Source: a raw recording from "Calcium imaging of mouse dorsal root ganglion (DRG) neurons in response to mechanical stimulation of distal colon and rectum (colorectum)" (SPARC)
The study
The authors characterise how colorectal sensory neurons respond to mechanical and chemical stimuli and map where they lie in thoracolumbar and lumbosacral DRGs. Colorectum, spinal nerves and attached DRGs are kept alive ex vivo in Krebs solution at 32–34°C.

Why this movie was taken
It is one of many recordings, collected across ganglia, animals and stimuli; it was not chosen for what it shows and may be uneventful. It shows the L6 DRG of a mouse in the zymosan group (treatment not described here). VGLUT2-lineage neurons express GCaMP6f (brighter when calcium rises); widefield. The stimulus, read from the file name, is probably graded colorectal distension (15 to 60 mmHg); onset times are not recorded. Only a small share of a ganglion's neurons serve the colon. Left: fluorescence, reduced in size. Right: the aligned field, each spot's rise over its baseline relative to its surroundings (black none, white 9%), lightly smoothed; it hides field-wide changes, and movement, focus shifts or debris can light it up. One frame in 7 of 1225 is kept (175), so brief events can be missed. No time stamps (complete recordings in the series last about 30–35 s); scale unknown.

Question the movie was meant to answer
Do any neurons in this ganglion change calcium during the recording, and if so which, when and for how long?

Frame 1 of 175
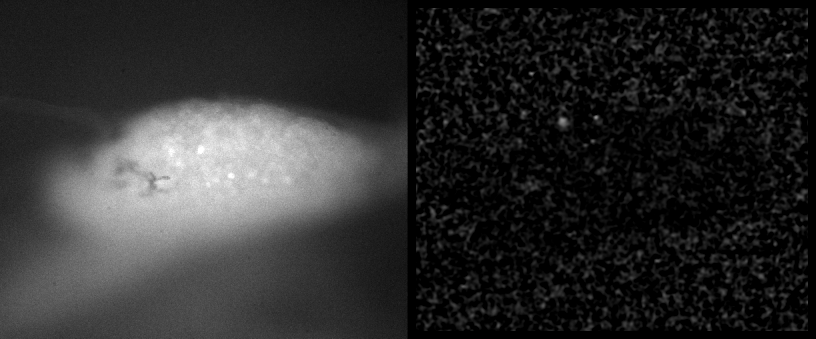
The L6 dorsal root ganglion is near rest, with perhaps one or two neurons slightly above baseline calcium. It holds the packed, rounded cell bodies of sensory neurons, each normally wrapped by satellite glia, and its tissue tapers into nerve or root at both ends. Each neuron has one axon that splits, one branch running to the periphery and the other to the spinal cord. In mice, L6 colorectal afferents travel mainly in the pelvic nerve.

Distension, the probable stimulus here, stretches the gut wall and opens mechanically gated channels in the endings. Spikes then travel up the axon and can invade the soma, where voltage-gated channels admit calcium and GCaMP6f brightens. The test is which few somata respond, and at what pressure.

A handful of somata outshine their neighbours, but raw brightness could mean more indicator, higher resting calcium or injury. The dark branching patch is probably pigment cells or a vessel. The rise map is mostly noise, apart from one faint soma-sized spot and a smaller one near the ganglion's upper edge. These could be spontaneous firing, calcium still falling from earlier activity, or slight movement; one frame cannot separate these, or link them to the colon.

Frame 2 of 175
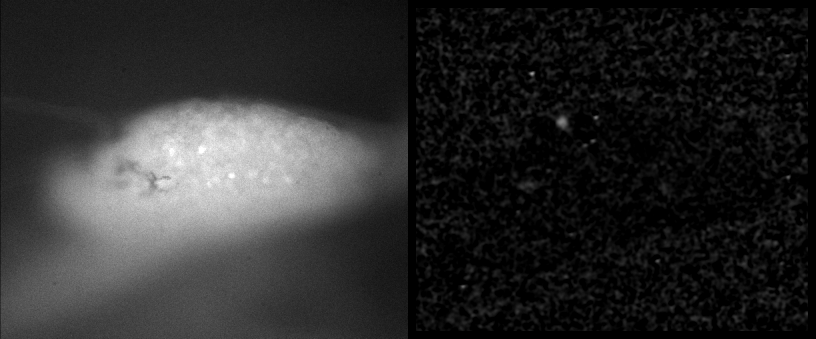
The ganglion stays near rest, with no new neuron clearly switching on. The one soma-sized spot, toward the ganglion's upper margin near the pigmented end, persists at about the same small rise. That makes single-frame noise less likely. If the recording lasts the usual 30–35 s, kept frames are only about 0.2 s apart, and somatic GCaMP6f signals often outlast that, so one neuron with slightly raised calcium fits. Ongoing firing, slow decay from earlier activity and a small displacement of the cell would still look alike.

The smaller spots deserve less trust: they are narrower than a soma, and a similar one lies outside the ganglion, where there are no cell bodies. A faint patch beside the dark branching structure probably reflects slight tissue movement against that contrast. Nothing here resembles afferents being recruited together by distension, but stimulus onset is unknown, so this says nothing yet about which neurons serve the colon.

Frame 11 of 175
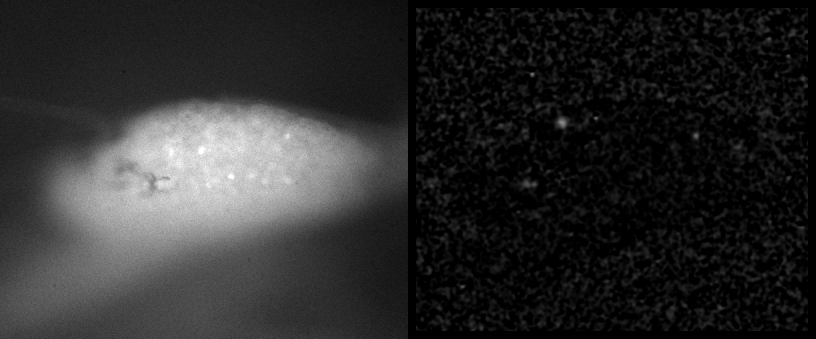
A second neuron switches on, in the upper part of the ganglion toward the end away from the pigment. Its soma starts to brighten at about frames 8–9 and by frame 11 stands about 13% above its resting level, while the other bright somata change by only about 1%. Such a local, compact rise most probably reflects a train of spikes reaching the soma and opening calcium channels.

The soma-sized spot near the upper margin did not hold steady: it faded after frame 3, was almost gone by frames 7 and 8, and returned by frame 11. At about 0.2 s per kept frame, that fits a neuron whose calcium decays and then rises with another burst.

The whole ganglion also moves very slightly around frames 7–10, by roughly a fifth of the second neuron's width. That could account for the patch beside the pigment, which fades and returns at nearly the same time, but hardly for a 13% rise in one soma when its neighbours stay level. The movement may be the first mechanical sign of the stimulus: if the colorectum stretches, it can pull faintly on the attached nerve.

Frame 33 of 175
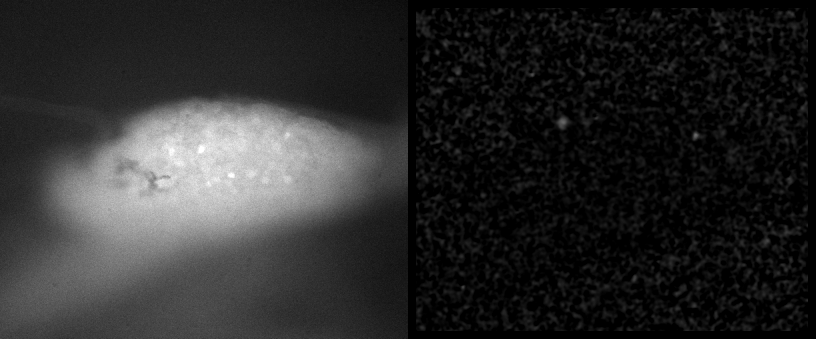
The second neuron keeps firing: its calcium peaks at about 16% above rest near frames 13–15, then settles at a plateau of about 12% that lasts through frame 33. That is roughly 4 s if the recording has the usual length. In mouse colorectal neurons imaged this way, GCaMP6f falls back within 1–2 s once spiking stops (PMC6513768), so slow clearance after one brief burst cannot hold the signal this long. An early peak followed by a plateau is the pattern of a slowly adapting stretch afferent, and pelvic muscular afferents adapt slowly to maintained distension (PMC6288476), although this movie does not show what is driving the cell.

The soma-sized spot near the upper margin rises and falls between about 2% and 5%, dimming around frame 18 and recovering by frame 22, which would suit sparse spiking. The patch beside the pigment is gone by frame 29, so both neuronal candidates outlast it, although local movement could still colour the first one.

A broader, blurred glow beyond the second neuron shows only around frames 15–18; it could be a deeper soma or a focus change. The narrow spot beside the first neuron has faded. No wider group has joined.

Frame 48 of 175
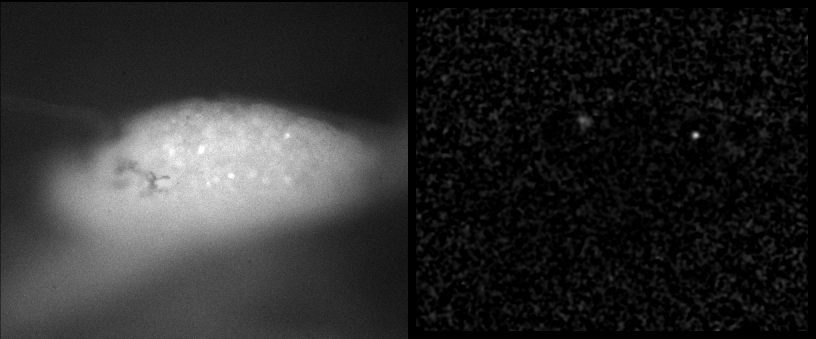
The second neuron stops firing and then starts again, more strongly. Its calcium drops from frame 35, halves within about 0.5 s and is down to a few percent above rest by frames 40–41. It then jumps at frame 42 and reaches about 18% by frames 45–47, above its earlier peak, while the soma brightens plainly in the fluorescence. The quick fall shows how fast this cell clears calcium once spikes stop, and the jump fits a new spike train opening somatic calcium channels.

The first neuron fades over frames 36–40 and falls silent. The dimmer, broader patch that appears by frame 43, at about 3%, lies beside it, toward the second neuron, so it is probably a different cell, perhaps a deeper soma blurred by scattering.

The ganglion shifts slightly again at about frames 40–42, by roughly a quarter of the second neuron's width, just as that neuron and the patch switch on. This is the second time a small shift has accompanied the second neuron's onset. A repeated stimulus pulling on the attached tissue, such as successive distension steps, would explain the pairing. The patch is weak enough that movement remains possible there.

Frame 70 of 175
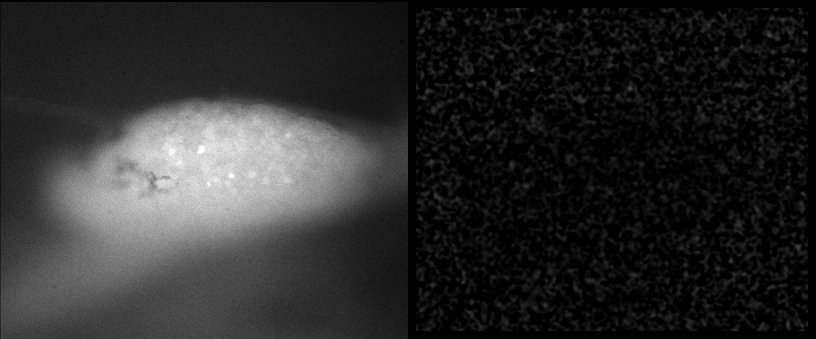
The second neuron sustains its firing for several seconds and then stops. Its calcium eases from about 18% above rest to 14% by frames 52–59 and about 11% by frames 60–68, then turns down and is at about 8% by frame 70. From onset to this turn is roughly 5 s at the usual recording length, about as long as its first episode. Because the same cell halved its calcium within about 0.5 s when the first episode ended, a single short burst could not stretch over 5 s; an adapting but continuing spike train fits better.

The broader patch holds nearly level to frame 65 and is almost lost by frame 70, so it switches on and off within about 0.6 s of the second neuron. Shared drive would produce that, and in this laboratory's earlier recordings distension was given in 5 s steps (PMC6513768), which matches the duration. A small displacement during such a step could also produce the patch, though it is less likely for the second neuron.

The blurred glow beyond the second neuron returns faintly around frames 59–63, then disappears, so it remains only a weak candidate. No larger group joins.

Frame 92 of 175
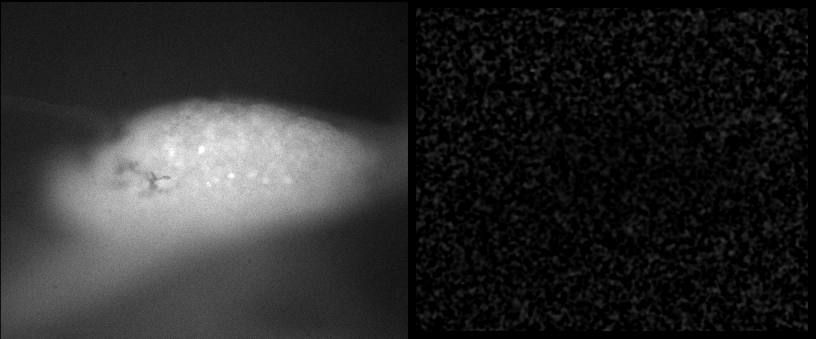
The ganglion becomes quiet over these roughly 4 s, at the usual recording length, and neither neuron that was active earlier fires again. The second neuron is still about 8% above rest at frame 70; it drops to about 4% by frame 74 and reaches rest by the mid-80s, merging with its neighbours. Nothing interrupts that fall, which is what calcium pumping and indicator release should look like once spiking has ended.

Its first two episodes began about 32–33 frames apart, so an evenly repeated stimulus would have come again near frame 73. The ganglion makes no shift there and the neuron gives no response, so either the stimulus is not regular or one step did not reach this ganglion.

One weak new candidate appears in the ganglion's lower, out-of-focus flank: a round, blurred patch absent at frame 74, present at frame 77, fainter at 81 and gone by 85. A deep soma firing a few spikes, its light spread by overlying tissue, could produce this, but so could a passing particle or a small focus change. A dim patch at the upper margin near the pigmented end, around frames 77–81, is barely above noise and could be edge movement.

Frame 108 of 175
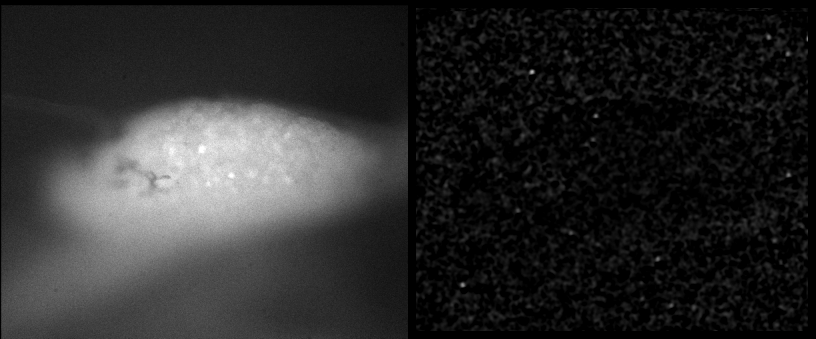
The second neuron begins to fire again at the very end of this interval. Both earlier sites stay at baseline through frame 107, roughly 3 s at the usual recording length, and then its soma rises by about 8% at frame 108, visible in the fluorescence before the smoothed rise map shows it.

The ganglion itself moves first. Between frames 106 and 107 it jumps by about half the second neuron's width, and by frame 108 the movement is larger; the aligned image gains a blank strip at its top edge. The scattered pinpoints that appear at the same moment are narrower than somata and lie mostly outside the ganglion, so they are fixed camera or dust marks displaced by the alignment, not firing neurons. The narrow spots in the first frames had the same origin.

This is the third time the second neuron has come on together with a shift, and the onset lies about twice 32–33 frames after the previous one, the spacing of the first two. A programmed stimulus such as stepped distension, tugging the ganglion through its nerve, fits that regularity better than chance handling, though its target is not shown.

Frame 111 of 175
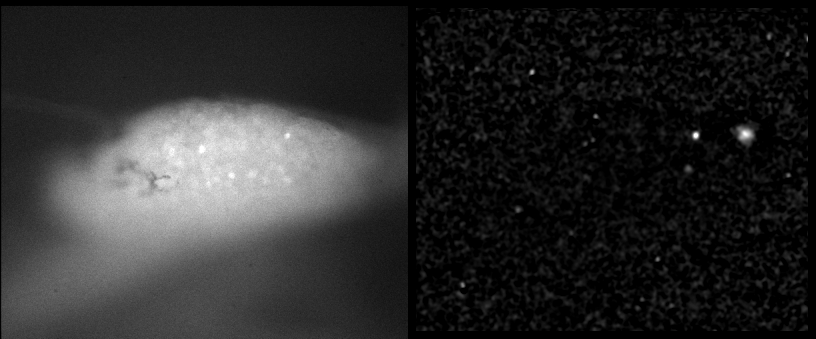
Three neurons or small groups are now firing almost together, the strongest recruitment so far. The second neuron climbs to about 21% above rest by frame 111, passing its earlier peaks. A broad, blurred site beyond it, toward the ganglion's tapering end, starts at frame 109 and is still climbing at about 10% by 111. A dimmer spot deeper in the ganglion, below the second neuron, rises to about 4–5% by 111.

The broad site is not the weak glow seen earlier: it is centred more than one of its own widths away, and was silent while that glow came and went. It is round and about twice as wide as the second neuron, so it is probably a deep or large soma, or close neighbours, blurred by overlying tissue. Its slower climb would fit continuing spikes adding calcium.

The order is shift, then second neuron one kept frame later, then the broad site one frame after that, all within about 0.4 s. A distension step exciting afferents of different threshold or conduction delay would look like this. A tug on the ganglion itself is less attractive for the second neuron, which responded almost as well to the two much smaller shifts.

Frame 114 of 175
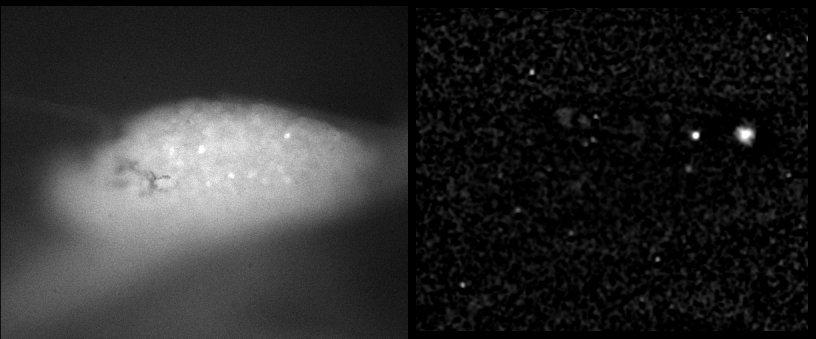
The neuron or cluster at the blurred site keeps gaining calcium, while the second neuron reaches its highest level. Over these roughly 0.6 s, at the usual recording length, the broad site's rise slows, reaching about 12% above rest by frames 113–114. The second neuron peaks at about 23% near frame 114, although the rise map clips at 9% and shows it as unchanging. Calcium entry is therefore still ahead of clearance in both, with GCaMP6f's own rise time adding to the slope.

The dimmer site below the second neuron drops back by frames 112–113 and returns to about 4% at 114. Single spikes at a low rate would give such separate small rises, and in this type of recording one action potential usually lifts GCaMP6f by more than 3% (PMC6513768).

A faint patch near the upper margin at the pigmented end emerges by frame 113 and is still there at 114. It may be deeper neurons joining late, or tissue still settling near that edge.

The two strong rises have outlasted the jump that preceded them and are still growing, which favours real firing.

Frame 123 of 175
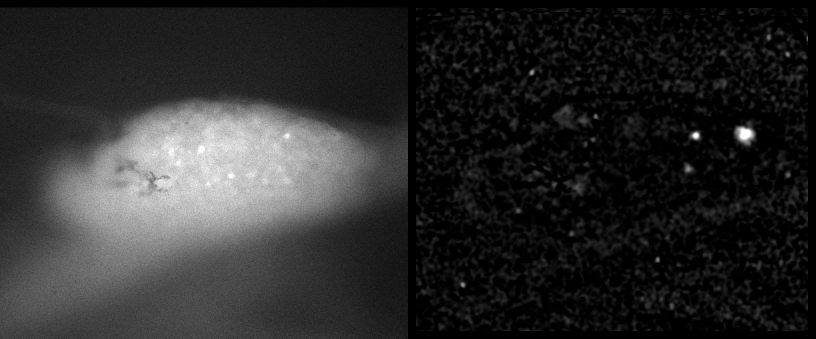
The neuron or cluster at the blurred site holds its calcium steady for the whole interval, roughly 1.8 s at the usual recording length, while the second neuron adapts slightly. The broad site levels off at about 14% above rest, a true plateau in the fluorescence and not just clipping of the rise map, so its spiking and clearance are in balance. The second neuron eases only from about 23% to 21%, and since it lost half its signal in about 0.5 s when its first episode ended, it must still be firing. A strong start with a slow sag is the usual course of a slowly adapting afferent under maintained stretch.

The site below the second neuron goes up and down between about 2% and 5%, as a sparsely spiking neuron would.

The patch beside the pigment grows from about frame 117, but the pigment branches become traced with it by 120 and faint banding crosses the lower flank at 123. The ganglion keeps creeping and its texture sharpens, so a slow focus change probably produces these, and it may add a little to the weak site. The upper-margin patches fluctuate and remain doubtful.

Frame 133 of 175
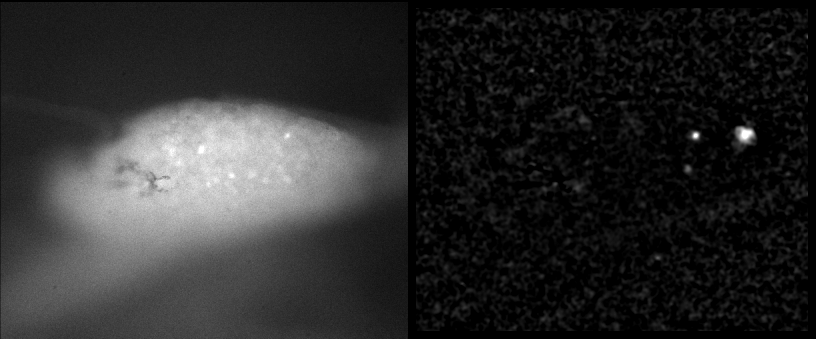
The second neuron and the neuron or cluster at the blurred site keep firing for another 2 s or so, at the usual recording length. The second neuron sags only to about 19% above rest, and the broad site stays at about 13–14%. Both have now held for some 25 frames, roughly 5 s, about the length of the second neuron's two earlier episodes, so they look like afferents encoding a maintained stimulus.

The site below the second neuron reaches its highest level, about 6% at frames 127–129, after repeated small rises. That is well above the drift of most other somata, so it is probably a third, sparsely firing neuron, with some help from the focus change.

From frame 132 the ganglion moves back quickly: the fixed pinpoints fade and the blank strip goes. The strong sites survive this, confirming real calcium signals, whereas the pigment-side and upper-margin patches weaken, favouring movement there. The return comes about 25 frames after the jump, or about 5 s, matching the length of the distension steps used in this laboratory's earlier work (PMC6513768), and so probably marks the end of one.

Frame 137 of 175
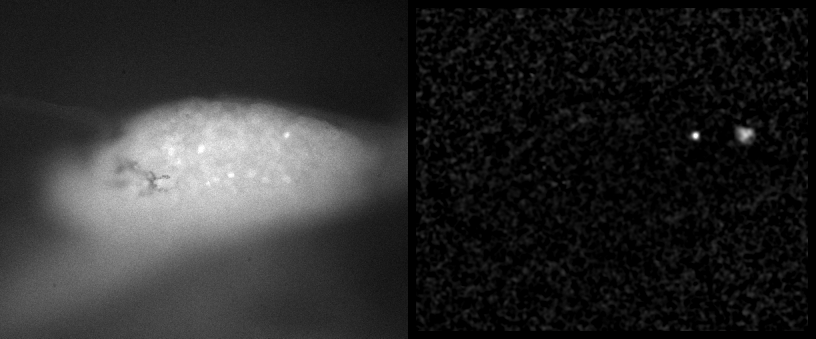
The neuron or cluster at the blurred site has begun to shed calcium, so its firing has slowed sharply. Its signal falls from about 13% above rest at frame 133 to about 9% at 136–137, within roughly 0.8 s at the usual recording length. The weak site below the second neuron fades too, to about 1–2%. A smooth decline of this kind fits pumps clearing calcium and GCaMP6f releasing it better than one abrupt displacement, though a slow focus drift could contribute.

The second neuron stays at about 21% throughout, if anything slightly higher than before, which argues against a focus change across this region. It is evidently still spiking, for in its first episode it lost half its signal in about 0.5 s.

The two cells therefore part ways after the ganglion's return at 132: one lets go within a second, the other carries on. If the return marks the release of a stimulus about 5 s long, the second neuron is firing after it, an afterdischarge that it did not show in its two earlier episodes. A distension step would fit that timing, but a direct pull on nerve or ganglion is not excluded.

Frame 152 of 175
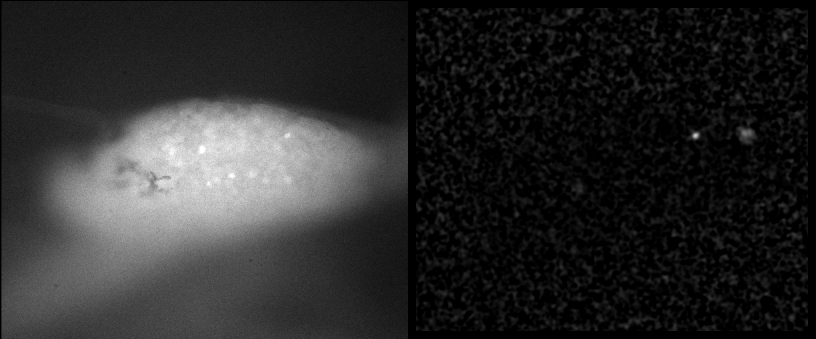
The neuron or cluster at the blurred site goes on firing sparsely after its main response has decayed. Its calcium falls to about 5.5% above rest by frames 141–144, then jumps to nearly 8% at frame 145 within a single kept frame and decays again to about 4.5% by 152. An abrupt step up with a slower fall is the mark of new spikes, so this tail is not clearance alone.

The second neuron eases from about 20% to 16–17% by frame 152, losing only about a quarter of its peak in the roughly 4 s since the ganglion moved back, at the usual recording length. Its earlier episodes ended far faster, so it too is still firing. Afterdischarge following a strong stimulus, or pressure not fully released, would both sustain this.

The site below the second neuron gives two brief rises of about 3%, around frames 139–140 and 145, each lasting a few frames. They have the size and speed expected of one or two action potentials in a colorectal neuron (PMC6513768). A dim patch beside the pigment also comes and goes, more probably movement there than firing.

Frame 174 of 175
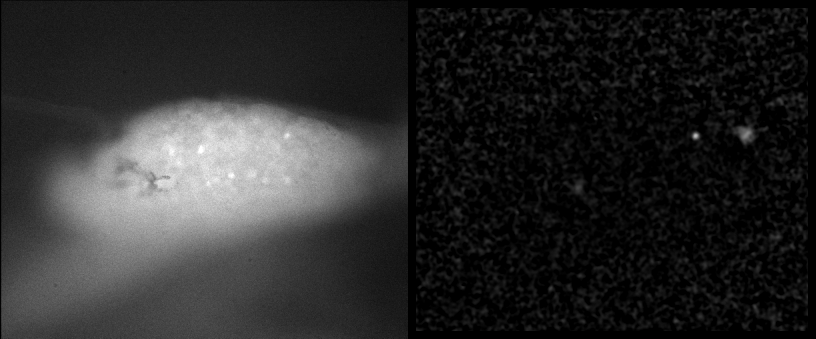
The second neuron and the neuron or cluster at the blurred site keep firing almost to the end of the recording. The second neuron stays at about 17–18% above rest, near the level of its earlier peaks, dipping to about 16% only at 174. The blurred site sits at about 4–5% but jumps to nearly 8% at frame 157 and to almost 7% at 172, each time within a kept frame and then decaying. With the jump at 145, these come about 2.5–3 s apart at the usual recording length, as occasional spikes or short bursts would.

Such discrete rises make slow clearance or leftover displacement a poor explanation. They fit afterdischarge or a stimulus only partly released; mitochondrial calcium release could add to the standing level.

The weak site below the second neuron gives one more brief rise of about 3% at frame 159. Beside it, a separate faint spot, about 2%, appears for roughly 1 s around frames 158–162 and may be another sparsely firing neuron. The dim patch near the pigment returns from about 160, again more likely movement than firing. A few responders in one ganglion suit sparse colonic innervation, but their target remains unproven.

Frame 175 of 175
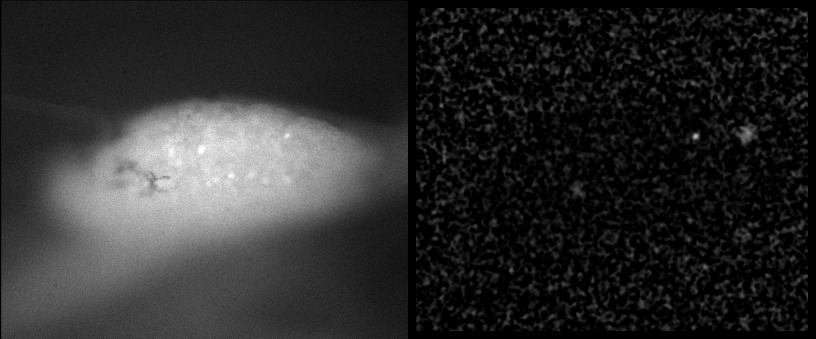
The second neuron and the neuron or cluster at the blurred site end the recording with calcium still above baseline, at about 15–16% and 5–6%. The grain of the rise map has coarsened everywhere, including outside the ganglion, so its slightly weaker spots in this last frame are noise rather than a drop in firing. The dim patch beside the pigment also persists and remains more likely movement than firing.

The answer to the movie's question is therefore a short list. The second neuron rises convincingly three times, at about frames 9–40, 42–80 and 108 to the end, the last for more than 13 s at the usual recording length. The blurred site responds only in the last episode, from 109. A weaker neuron below the second one fires sparsely from 109 to 134 and briefly afterwards. The first neuron, active only before about frame 38, and the patch beside it, at about 42–68 and 113–136, are possible responders.

Each onset of the second neuron comes with a small shift of the ganglion, at intervals fitting a repeated mechanical stimulus of about 5 s. Because recovery from the last one is never seen, its full duration is unknown, and a colonic origin is likely but not shown.

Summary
Sensory neurons in the L6 DRG carry signals from body tissues to the spinal cord. Spikes can invade their somata and open calcium channels, brightening GCaMP6f. Most visible somata showed no clear calcium rise. Times assume a 30–35 s recording. The second neuron responded three times, from about frames 9 (about 1.5–2 s), 42 (about 7–8 s) and 108 (about 18.5–21.5 s). Each time it rose within about 1 s, peaked at about 16%, 18% and 23% above rest, and then held a slowly sagging plateau. The first two plateaus lasted roughly 5 s before calcium cleared; between about frames 80 and 107 the cell was silent. Each onset came with a shift of the whole ganglion, slight at about frames 8 and 41 and larger at 107. In the third episode a blurred site nearer the tapering end joined from 109, with a weaker site below the second neuron. The blurred site may be a deep soma or several. The ganglion moved back at 132. The blurred site then lost over half its rise by 143 but jumped again at 145, 157 and 172, and the second neuron stayed high to the end, so both were probably still firing.

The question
Yes. The second neuron changes calcium convincingly three times: about frames 9–40 and 42–80 (each about 5 s of sustained signal, then decay; see 33, 48, 70) and 108 to the end (about 12–14 s; see 111, 133, 175). The blurred site responds only in the third, and its cell number is unresolved. The site below the second neuron is a weaker, probably real responder at 109–134, with brief rises near 139, 145 and 159. The early upper-margin spot (to about frame 38) and the patch beside it (about 42–68 and 113–136) are possible responders; the pigment-side patches are more likely movement. The final response is cut off by the recording's end, and brief events could be missed. Pressure is not recorded, but the shifts suggest its timing: another recording of this ganglion shifts at nearly the same frames, and in the laboratory's earlier study distension came in 5 s steps (PMC6513768). A colonic origin is therefore likely, but not shown.

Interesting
1. The second neuron's first two responses ended with their roughly 5 s episodes, but the third outlasted the ganglion's return by more than 8 s. Afterdischarge from a stronger step, sensitization after zymosan, or pressure that failed to fall could do this. I am confident of the difference, not its cause. Repeated distensions with synchronized pressure and axonal recording, compared with controls, would test it.

2. The shifts began at about frames 8, 41 and 107, as if steps came every 33 frames and one, near 74, was missing: neither the ganglion nor the neuron reacted then. A step that was not delivered is a guess. The second neuron also responded almost as well to the two slight shifts as to the large one, which argues against a direct tug on its soma. Moving the ganglion without distension, and distending with conduction blocked between colon and ganglion, would settle this.

3. The second neuron and the blurred site rose within about 0.2 s of each other, but the blurred site was silent in the first two episodes. A higher threshold is the simplest reading. Coupling through satellite glia, which increases in mouse DRGs after colonic inflammation (PMC4602093), is possible but speculative, especially since the sites are not adjacent. Randomized pressure steps, selective stimulation of one cell, and gap-junction blockers would test it.

